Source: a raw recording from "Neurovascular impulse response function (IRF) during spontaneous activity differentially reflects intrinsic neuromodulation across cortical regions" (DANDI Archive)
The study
The authors image the dorsal cortex of awake, head-fixed mice through a wide-field microscope during spontaneous activity, and ask whether the coupling between neuronal activity and blood vessels depends on neuromodulation and arousal, and differs across cortical regions.

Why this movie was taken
It is one of many resting recordings, not chosen for its content; the excerpt comes from the half of the run where pupil size varies most. Female Thy1-jRGECO1a mouse, no stimulus, one of two imaged hemispheres, front up, midline at right (may be rotated or mirrored). Four simultaneous panels of the same field, brighter meaning more, left to right: neuronal calcium (jRGECO1a), acetylcholine (GRAB-ACh), total hemoglobin (blood volume), deoxyhemoglobin. All show change from baseline, smoothed, each with its own fixed grey scale. Clip 0 to 37.2 s, 187 frames about 0.2 s apart, each averaging two. Spatial scale not recorded; single cells not resolved; black is outside the brain mask. Vessel outlines or dimming in panels 1-2 can be artefacts. Pupil, recorded separately (run median 0.28 of eye diameter), was about 0.5 at the start, 0.37 at 3-4.5 s, 0.57 at 9-12 s, then mostly 0.3-0.4; whisking stayed at or below 0.16 of run maximum.

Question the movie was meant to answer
How do calcium, acetylcholine and hemoglobin signals vary across the cortex and over time, and how do they relate to one another and to pupil size?

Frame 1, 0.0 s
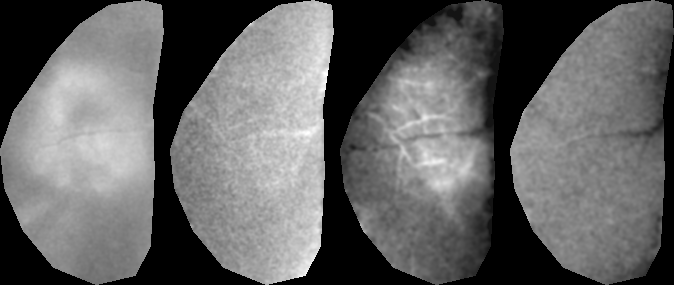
Pyramidal neurons of the dorsal cortex, the main Thy1-driven jRGECO1a carriers, are being watched alongside the blood supply they help to control. Basal forebrain axons release acetylcholine, which GRAB-ACh reports. In other work, active neurons and interneurons signal arterioles to dilate within about a second, so blood volume rises and fresh inflow usually washes out deoxyhemoglobin; noradrenaline, which rises with arousal, tends to constrict vessels. The recording asks whether arousal and cortical region alter this coupling.

The mouse begins fairly aroused (pupil about 0.5, against a median of 0.28). Calcium is raised in the central cortex, probably somatosensory and neighbouring areas, forming a broad patch around a less active core, while the frontal and posterior cortex stays lower. Total hemoglobin is high over much the same territory, with bright branching surface vessels, probably dilated arteries; since blood lags neurons, this may partly reflect activity before the clip. Acetylcholine is more diffuse and higher toward the midline, but the midline border is at the same moment poor in total hemoglobin, so weaker absorption may exaggerate that gradient; its bright vessel line is probably residual blood contamination too. Deoxyhemoglobin is nearly uniform, but is low along the midline and in a vessel running to it, probably a draining vein carrying better-oxygenated blood. One frame cannot establish the order of these events.

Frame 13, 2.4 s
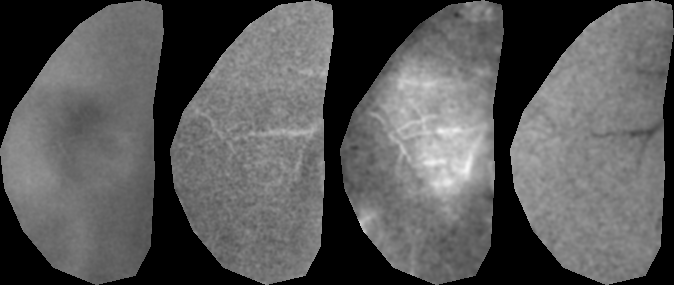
Pyramidal populations in the central cortex are going quiet, while their blood supply is slower to follow. Calcium does not fade evenly. The lateral cortex drops first, leaving a posteromedial patch active at 0.8 s, then most of the hemisphere rebounds at 1.0-1.2 s, and a frontolateral patch stays strong from 1.6 to 2.0 s. By 2.4 s all have collapsed, leaving the central core lowest and the lateral cortex relatively higher. Regional networks therefore differ in timing, on top of a rise and fall that the whole hemisphere shares.

Total hemoglobin climbs at first and is still high over the central and medial cortex after calcium has fallen, which fits arterioles relaxing back more slowly than neurons fall silent. The vein toward the midline gains total hemoglobin but stays low in deoxyhemoglobin, probably because well-oxygenated blood is draining through it.

Acetylcholine fluctuates but ends lower, particularly near the midline, as the pupil shrinks toward 0.37. This is consistent with waning arousal, though one decline cannot show that acetylcholine caused the calcium drop.

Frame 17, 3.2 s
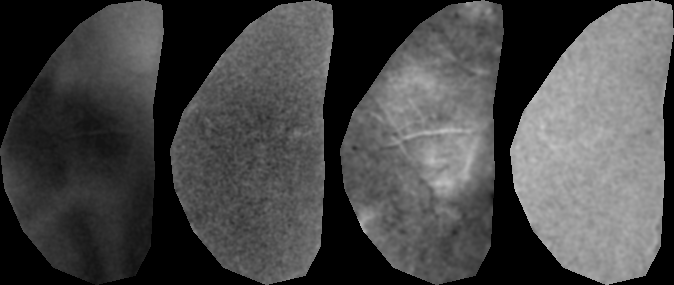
Pyramidal neurons sink into a deeper, near-hemisphere-wide lull, and the blood supply now follows. The quiet central core spreads until calcium reaches the display floor at 2.8 s, hiding its true minimum. Recovery is partial and regional: a posteromedial area is less silent than the rest at 2.8-3.0 s but quiet by 3.2 s, when frontomedial cortex, probably secondary motor, returns close to baseline while central and lateral areas stay low. Even in the lull, networks differ in depth and timing.

Total hemoglobin declines gradually over central and medial cortex, trailing the calcium collapse by roughly half a second, consistent with arterioles relaxing back. Deoxyhemoglobin rises almost everywhere and the draining vein loses its contrast, so the well-oxygenated outflow is ending. With blood volume falling, this probably means washout is waning faster than oxygen use.

Acetylcholine falls broadly, lowest centrally, as the pupil nears 0.37. That fits waning arousal, but residual blood or shared calcium-related signal could contribute to the central dip.

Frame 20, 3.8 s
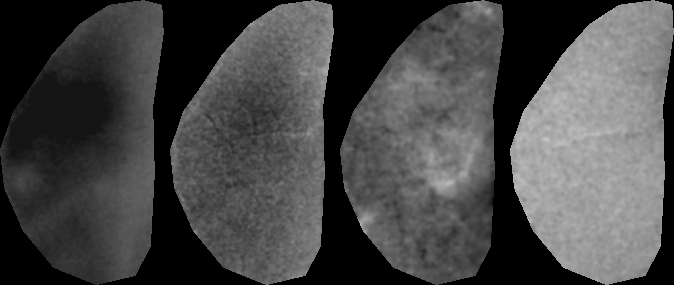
Pyramidal populations divide into a silent lateral zone and a medial one that briefly recovers. Between 3.2 and 3.4 s, calcium in central-lateral cortex, probably largely somatosensory, drops to the display floor, while posteromedial cortex, probably retrosplenial and medial visual areas, climbs. Medial activity gets back to about baseline at 3.6 s, no higher, and fades by 3.8 s. Such fast, opposing changes favour shifting network activity over arousal alone.

Blood volume keeps falling, most clearly in central cortex and the vessel toward the midline, but a posteromedial patch persists. That patch was already there before the calcium rise, so it is probably left over from earlier dilation. The lateral stretch of the vessel now stands out as slightly richer in deoxyhemoglobin, supporting its identity as a vein, probably carrying less oxygenated blood as inflow wanes.

Acetylcholine dips centrally but recovers somewhat toward the midline, while the pupil is small. This regional pattern partly parallels calcium, so local release or signal cross-talk are both possible.

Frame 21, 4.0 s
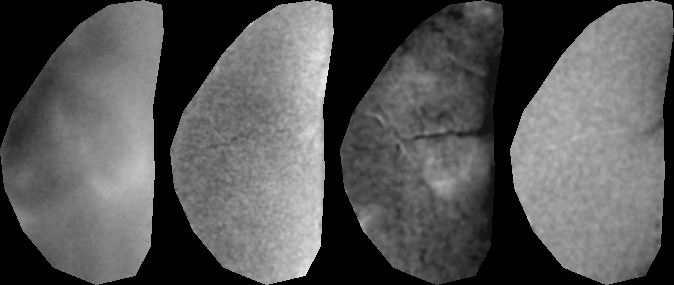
Pyramidal populations across almost the whole hemisphere reactivate together, ending the lull within one 0.2 s step. Calcium leaves the display floor in central cortex and reaches its highest level posteromedially, probably in retrosplenial and medial parietal cortex, while the frontolateral and lateral edges lag. Such synchrony suggests a shared thalamocortical or arousal-related drive, in contrast to the regional split just before.

Acetylcholine also rises, mostly along the midline. With the pupil still small and its large dilation seconds away, this could be an early arousal shift, but one step cannot order acetylcholine and calcium.

Blood volume has not answered this burst, as expected so soon: the posteromedial patch predates it. Instead, the vein and midline border abruptly lose total hemoglobin, with deoxyhemoglobin also lower at the vein's medial end. This is too fast and too confined to large vessels for ordinary neurovascular coupling; sudden venous emptying or slight brain movement is likelier. Less hemoglobin absorption there could exaggerate the midline acetylcholine rise.

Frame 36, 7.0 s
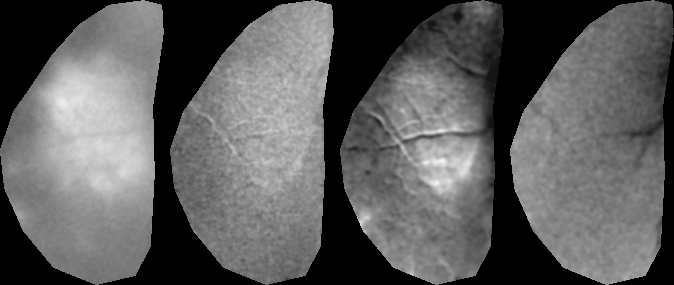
A burst of pyramidal activity is followed by a full blood response, the clearest neurovascular sequence so far. Calcium spreads through central cortex by 4.4 s and peaks at 4.6 s, then its frontolateral part fades while posteromedial activity persists to about 6 s. Blood volume is already climbing over central and posteromedial cortex by 4.4 s, roughly half a second after the reactivation, and peaks near 5.6-6.0 s, about a second after the calcium peak, with bright branching vessels that are probably dilating surface arteries. The medial vein and its tributary become low in deoxyhemoglobin from about 5.2 s, deepest near 6.0 s, so inflow is probably outpacing oxygen use.

Calcium then rebuilds around the central core and fills it by 6.8-7.0 s, while blood volume is already receding; any response to this second burst is still due.

Acetylcholine drops by 4.4 s, then rises broadly to about 5.8-6.4 s, consistent with growing arousal before the later pupil dilation, although its vein-shaped streak is probably hemoglobin contamination. The midline rise at 4.0 s vanished with the venous darkening, so it was probably artefact; similar darkening with paired vessel edges at 7.0 s favours brain movement.

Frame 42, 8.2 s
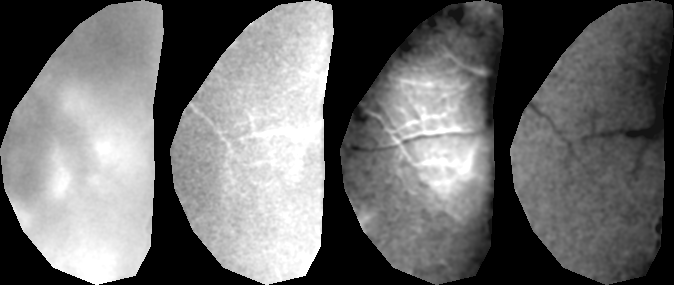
Cortical activity is growing from a central burst into a hemisphere-wide state, probably the start of an arousal event, as acetylcholine rises just before the large pupil dilation at 9-12 s. Pyramidal calcium stays high in central cortex and builds in posteromedial cortex by 7.8 s, then spreads abruptly at 8.0 s into posterior cortex, probably visual areas, more than doubling there within one step. By 8.2 s posterior cortex is as active as the posteromedial focus, while frontal cortex remains low.

Acetylcholine climbs modestly by 7.8-8.0 s, then jumps everywhere by 8.2 s, most strongly medially. The rise extends well beyond vessels, so broad basal forebrain release is possible, but midline hemoglobin loss and the simultaneous fall in deoxyhemoglobin could exaggerate it.

The blood response awaited from the second burst has arrived: central blood volume and branching arteries peak near 7.6 s, then ease. Posterior cortex has not yet filled. Deoxyhemoglobin falls broadly by 8.2 s, deepest in the vein and midline, consistent with washout. The midline's abrupt loss of total hemoglobin, however, again suggests venous emptying or movement.

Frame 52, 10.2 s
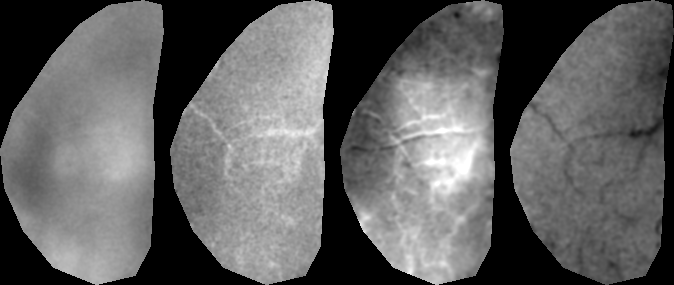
Pyramidal activity peaks twice and then collapses, while the awaited posterior blood response arrives. Calcium intensifies to the display ceiling in central patches by 8.4-8.8 s, dips laterally at 8.8 s, and returns in a second hemisphere-wide peak at 9.2 s, strongest in posterior cortex. It then falls everywhere by 10.2 s, lowest laterally. The pupil is still wide (about 0.57), but in other work pupil size trails cortical neuromodulation by about 0.5-1 s [PMC5105162], so arousal may already be waning.

Posterior cortex, probably visual, gains blood volume and bright branching vessels from 8.6-8.8 s, and is full by 9.0 s, so it follows its calcium rise at 8.0 s by about 0.6-1 s. Central blood volume stays high but frontal cortex remains poor, so the response is regional. Deoxyhemoglobin reaches its lowest level near 9.2 s and then climbs, although the draining veins still stand out as low in it.

Acetylcholine is high at 8.2-8.4 s, dips, peaks again at 9.4 s as the pupil widens, then falls broadly. Both peaks coincide with midline hemoglobin loss and low deoxyhemoglobin, so movement or hemodynamic contamination probably adds to any release.

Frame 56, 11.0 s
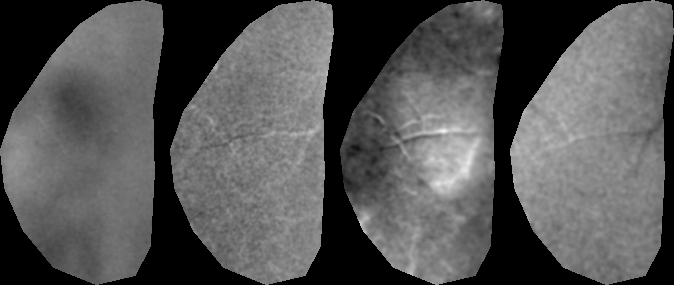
Pyramidal populations settle into a patchy lull and the blood response begins to unwind, all while the pupil is still wide (about 0.57). Calcium loses its last medial activity by 10.6 s, leaving two quiet zones, one central-frontolateral, probably somatosensory, the other posterior, probably visual. The posterior one partly recovers by 11.0 s, while the lateral edge becomes relatively active.

Blood volume recedes in posterior and frontal-central cortex, leaving a posteromedial remnant, consistent with arterioles relaxing after calcium fell. Deoxyhemoglobin rises broadly, and the vein loses its well-oxygenated signature laterally first; by 11.0 s its lateral part is relatively rich in deoxyhemoglobin while its medial end stays low. This suggests less oxygenated blood moving toward the midline, or lateral inflow waning earlier.

Acetylcholine falls broadly. Because the pupil trails cortical neuromodulation by about 0.5-1 s in other work [PMC5105162], this fits arousal already waning behind a pupil that has yet to shrink. Its vein streak fades and reverses laterally just as deoxyhemoglobin rises there, strengthening the contamination reading; part of the broad fall could share that cause.

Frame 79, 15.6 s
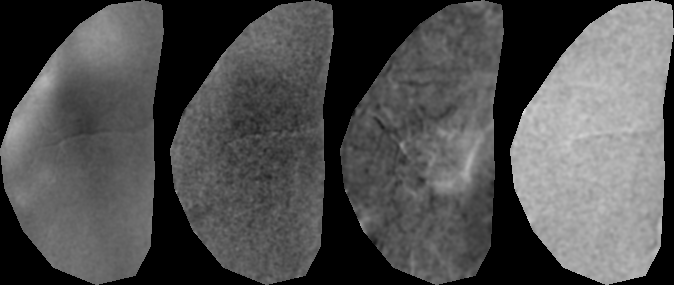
Pyramidal activity moves out of the central cortex to its lateral and frontal margins while the pupil shrinks back to about 0.4. Calcium persists laterally and spreads along the frontolateral edge by 13.0 s, around a quiet, probably somatosensory, core. At 14.0 s a focal frontolateral spot and a posteromedial patch briefly flare within a modest hemisphere-wide rise; by 15.6 s the margin dominates again, favouring network turn-taking.

Central blood volume keeps sinking to about 13.2 s. At 14.0 s total hemoglobin steps up across the hemisphere, too suddenly and broadly to be a local answer to the marginal firing, but it then stays raised for about a second while deoxyhemoglobin falls to a low at 14.8-15.0 s and the vein becomes low in it. That delayed part fits a small washout after the flare. Before it, deoxyhemoglobin had risen along the whole vein by 11.6 s, consistent with less oxygenated blood reaching its medial end; by 15.6 s it is rising again. The posteromedial blood patch persists without sustained calcium, so my "left over dilation" reading is doubtful; a slow baseline offset is possible.

Acetylcholine, after fluctuating, is lowest centrally at 15.6 s, fitting waning arousal, but it mirrors the calcium map, so cross-talk or contamination remains possible.

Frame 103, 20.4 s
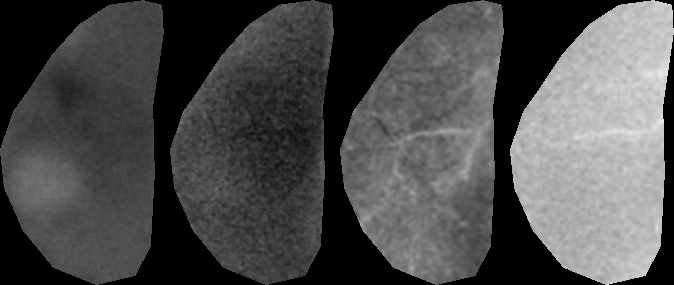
Pyramidal populations keep taking turns across the cortex, then sink together into a lull by about 19-20 s, while the pupil is mostly a steady 0.3-0.4, so these changes need no large arousal shift. Calcium at the frontolateral and frontal margin gives way by 17.2-17.4 s to a posteromedial patch and a small central focus. From 18 s it declines nearly everywhere, leaving a posterolateral population, probably sensory cortex, standing out from about 19.6 s.

Blood volume rises broadly to 17.8 s, about 0.4 s after the central burst, and deoxyhemoglobin is low near 18.2-18.4 s, a plausible small response, although a midline hemoglobin loss begins the drop. Through the lull deoxyhemoglobin climbs, especially in the vein, to a peak at 19.8 s, as expected if inflow wanes with firing. By 20.4 s it is easing while total hemoglobin edges up with clearer vessels in lateral and posterior cortex, so modest resupply may be starting.

Acetylcholine ends lowest medially, away from the calcium patch, so cross-talk alone cannot explain its map. Its lows at 16.2-17.0 and 19.6-20.4 s coincide with raised deoxyhemoglobin, leaving reduced release and residual blood absorption both plausible.

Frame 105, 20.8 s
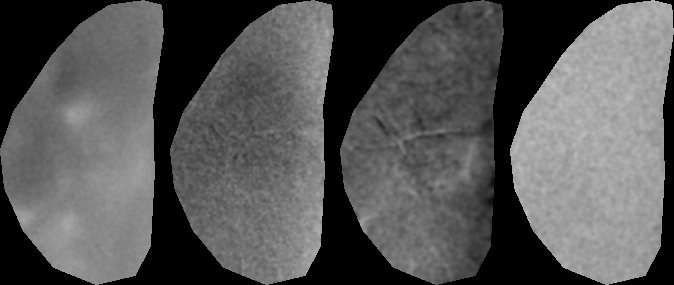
Pyramidal populations across the hemisphere leave the lull together within 0.4 s, faster than blood could follow, and activity changes hands as they do. At 20.6 s the frontolateral margin and a frontal patch, probably motor cortex, flare while the posterolateral patch loses its prominence. By 20.8 s the margin has subsided, and calcium is higher posteromedially, with small foci in central cortex, probably somatosensory, and posterior cortex, possibly visual. Such discrete, brief foci point to local circuits being recruited in turn, on top of the broad rise.

Deoxyhemoglobin, already easing, drops abruptly everywhere by 20.6 s and the vein loses its contrast, while total hemoglobin falls by 20.8 s, most at the midline. Arterioles cannot constrict that fast, so venous emptying or movement is likelier.

Acetylcholine rises broadly, strongest medially where hemoglobin is lowest. Release could contribute, but reduced absorption explains this as well, and may inflate the calcium background too.

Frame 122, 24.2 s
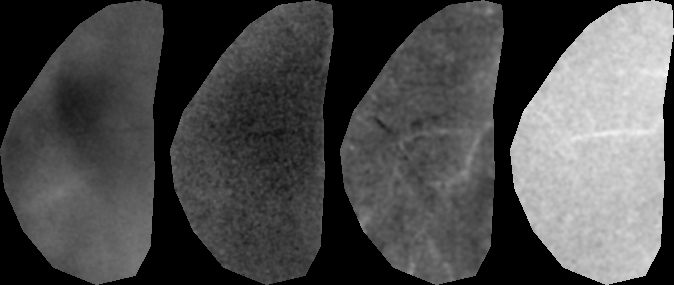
Pyramidal cells at a frontal-central site, probably sensorimotor cortex, go from repeated firing to silence in about a second, as the deepest point of a hemisphere-wide lull. The focus seen at 20.8 s peaks at 21.0 s and persists weakly at 21.4 s as the frontolateral margin activates, then flares again at 21.8 and 22.4 s during a broad rise. Between 23.2 and 23.6 s calcium falls everywhere, deepest at this site, along with the adjoining margin and a posterior patch. The posterior patch recovers by 24.2 s while the frontal-central site stays low and posterolateral cortex is relatively active. A shared withdrawal of excitatory drive, strongest here, could explain this; recruited inhibition is another possibility.

Blood volume rises slightly and broadly by 22.8-23.4 s, partly rebounding from a midline loss, but no patch matches the focus. Once firing stops, total hemoglobin declines and deoxyhemoglobin climbs from 23.8 s, strongest in veins, suggesting that inflow falls away faster than oxygen use.

Acetylcholine falls from 22.4 s, most centrally and medially. It is already low at 23.6 s, before most of the deoxyhemoglobin rise, so reduced release probably contributes, although blood absorption may deepen the fall by 24.2 s.

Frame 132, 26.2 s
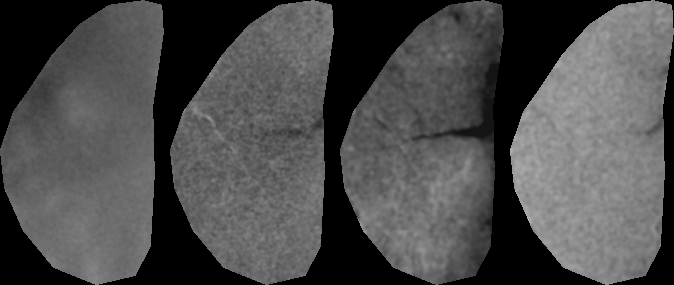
Blood supply catches up with neuronal demand, turning a phase of poor oxygenation into washout. Deoxyhemoglobin climbs to 24.8 s, brightening the vein and its tributaries, then falls, steeply by 26.2 s, while total hemoglobin rises across central and posterior tissue at 25.6-26.0 s. More blood with less deoxyhemoglobin points to arteriolar inflow. The lateral tributary becomes low in deoxyhemoglobin by 25.6 s while the main vein is still rich in it, so fresher blood probably drains from lateral cortex first, although an artery running beside this tributary could add to its signal.

Pyramidal activity could have triggered this: a lateral-central patch is active at 24.6 s, then posterior and medial cortex at 25.2 s, about 0.4 s before blood volume rises. The frontal-central site recovers with them at 25.2 s, dips again with central cortex to 26.0 s, and returns weakly by 26.2 s.

Acetylcholine rises at 25.2 s, relapses, and rises again at 26.2 s, both times as midline hemoglobin abruptly vanishes. The tributary meanwhile appears as a bright acetylcholine streak, so absorption or movement contributes strongly; release is possible but unproven. The same midline loss makes the last step of the deoxyhemoglobin fall partly suspect.

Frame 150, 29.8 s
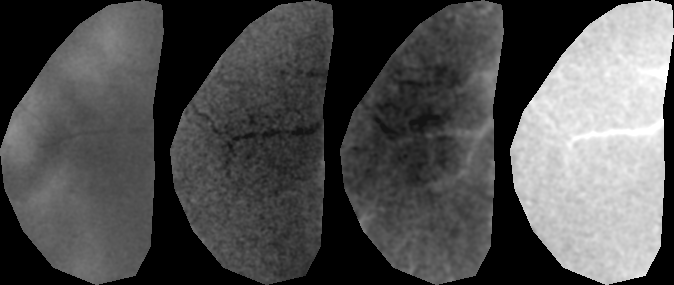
Blood supply to central cortex shrinks after its neurons fall silent, so inflow here appears to follow demand down. Pyramidal foci in frontal-central cortex flare at 26.4, 27.4 and most strongly 28.0 s, when lateral cortex joins a broad calcium rise. By 29.2 s the frontolateral and central populations are nearly silent while posterolateral cortex is spared, and by 29.4-29.8 s the frontolateral margin and a frontal patch, probably motor, have rebounded.

Total hemoglobin is mildly raised across the hemisphere from 27.8 to 28.6 s, partly before the 28.0 s burst, so little of it can be a response. It then falls from 28.8 s, most in the central cortex where calcium fell furthest, and by 29.8 s branching vessels there are depleted, probably constricted arteries. Deoxyhemoglobin climbs steadily from 29.2 s, most in the veins. Less blood that is poorer in oxygen fits reduced inflow after neuronal drive was withdrawn; noradrenergic constriction is another possibility.

Acetylcholine peaks at 27.4 s with another midline hemoglobin loss, so that peak is suspect. Its central fall by 29.2 s precedes most of the deoxyhemoglobin rise, so waning release may contribute, but the dark veins at 29.8 s show strong absorption.

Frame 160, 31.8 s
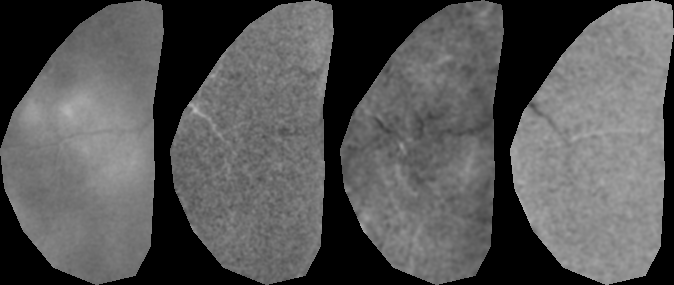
Cortical tissue passes its poorest oxygenation and begins to be resupplied, so the shortage at 29.8 s was brief. Central blood volume starts recovering by 30.2 s, while most cortex is still quiet, yet deoxyhemoglobin keeps climbing to the display ceiling near 30.4 s as the vein fills, probably because oxygen-poor blood is still draining. Deoxyhemoglobin then eases, drops sharply by 31.2 s and again by 31.8 s. The lateral tributary becomes low in it while the main vein stays slightly rich, repeating the lateral-first washout of 26.2 s. Midline hemoglobin loss at 31.2 s, and weakly at 31.8 s, means venous emptying or movement probably adds to the drops.

Lateral pyramidal populations fall silent at 30.2 and 30.8 s, with frontolateral firing between, suggesting rapid excitation-inhibition alternation. Activity then returns at a frontal-central focus and a posteromedial patch by 31.2-31.4 s, which join broadly by 31.8 s, too late to explain the blood recovery. A slow vascular oscillation or a delayed response to earlier marginal firing could.

Acetylcholine reaches its floor medially at 30.4 s and rebounds at 31.2 s, mirroring deoxyhemoglobin. The tributary is bright in acetylcholine exactly where deoxyhemoglobin is low, so absorption probably contributes strongly.

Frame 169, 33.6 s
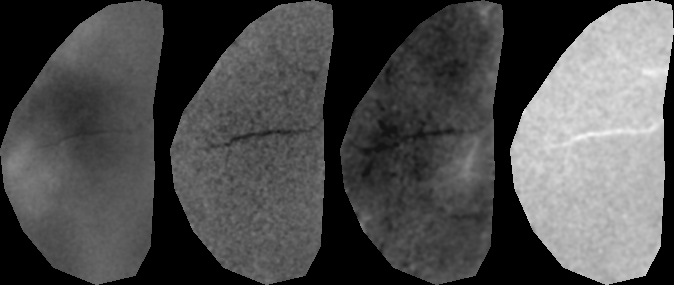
Cortical blood volume drops sharply while pyramidal firing is still high, the clearest mismatch between demand and supply so far. By 32.2 s the main vein follows its lateral tributary and becomes low in deoxyhemoglobin, consistent with fresher blood draining toward the midline. That signature then fades, in the vein's lateral stretch slightly first, and by 33.6 s the vein is strongly rich in deoxyhemoglobin.

Pyramidal cells at the frontal-central focus fire strongly at 32.4-32.8 s, within a hemisphere-wide peak at 32.6 s, yet blood volume falls across the whole hemisphere, lowest at 33.2 s, before deoxyhemoglobin climbs. Firing shifts posterolaterally as the focus falls silent by 33.6 s. The fall at 29.8 s came after silence; this one begins during firing, so arousal-related constriction or a slow vascular oscillation may be overriding local demand, though paired vessel edges suggest movement contributes.

Acetylcholine peaks near 32.6 s and is low by 33.6 s. It falls although total hemoglobin also falls, so blood volume alone cannot explain it; waning release is possible, but the vein's bright-to-dark reversal again mirrors deoxyhemoglobin.

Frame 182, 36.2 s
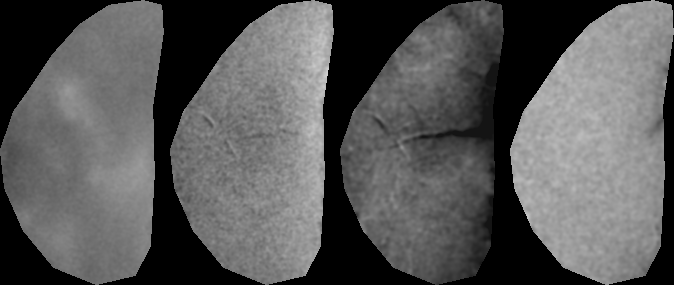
Cortical veins stay rich in oxygen-poor blood for about two seconds while firing is low, then lose it abruptly. Blood volume recovers from 33.8 s toward its usual level, but deoxyhemoglobin holds a plateau from 33.8 to 35.0 s, so slow flow or outflow, not simply less blood, probably keeps the tissue poorly oxygenated. It eases gradually to 36.0 s, then drops everywhere in one step at 36.2 s as the vein and midline lose total hemoglobin. Paired vessel edges favour movement for that last step, with real venous emptying possible.

Pyramidal firing keeps moving meanwhile. The frontal-central site is most silent at 34.0-34.4 s, frontolateral margin populations fire at 34.8 and again by 35.4 s, and the lateral edge flips from quiet to active by 35.8 s. At 36.2 s the silenced site refires alongside posteromedial cortex. Mildly raised frontolateral blood volume could be an early response to the marginal firing.

Acetylcholine sinks medially at 34.8-35.8 s, then jumps most at the midline, mirroring hemoglobin again. Absorption probably dominates, so release remains unproven.

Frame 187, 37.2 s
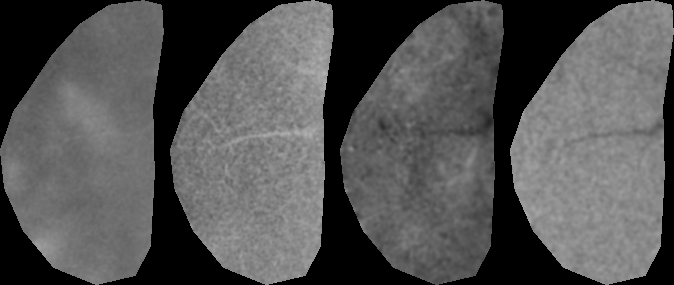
Cortical tissue finishes the clip with a probable washout, as blood poorer in deoxyhemoglobin drains through the main vein by 37.0-37.2 s. Blood volume first swells across the hemisphere to 36.8 s, most in frontolateral and frontal-central cortex with brighter branching vessels, plausibly dilation answering the frontolateral margin firing of 35.4-36.0 s, then recedes. Deoxyhemoglobin starts falling at the top of this swell, which supports washout, though total hemoglobin in the vein is also reduced at the end. The vein refilled with total hemoglobin by 36.6 s, so the clearing at 36.2 s was a transient, probably movement, and not lasting venous emptying.

Pyramidal firing outpaces this blood response. The frontal-central focus, still strong at 36.4 s, fades by 36.6 s while medial and posterior cortex stay active, the lateral edge follows by 36.8-37.0 s, and by 37.2 s the frontal-central population refires as an elongated band, again suggesting networks taking turns.

Acetylcholine falls to 37.0 s, lowest medially, even as both hemoglobin signals ease from 36.8 s, so absorption alone does not explain that last step; reduced release is possible. Its jump at 37.2 s coincides with hemoglobin loss and a bright vein streak, so contamination probably contributes.

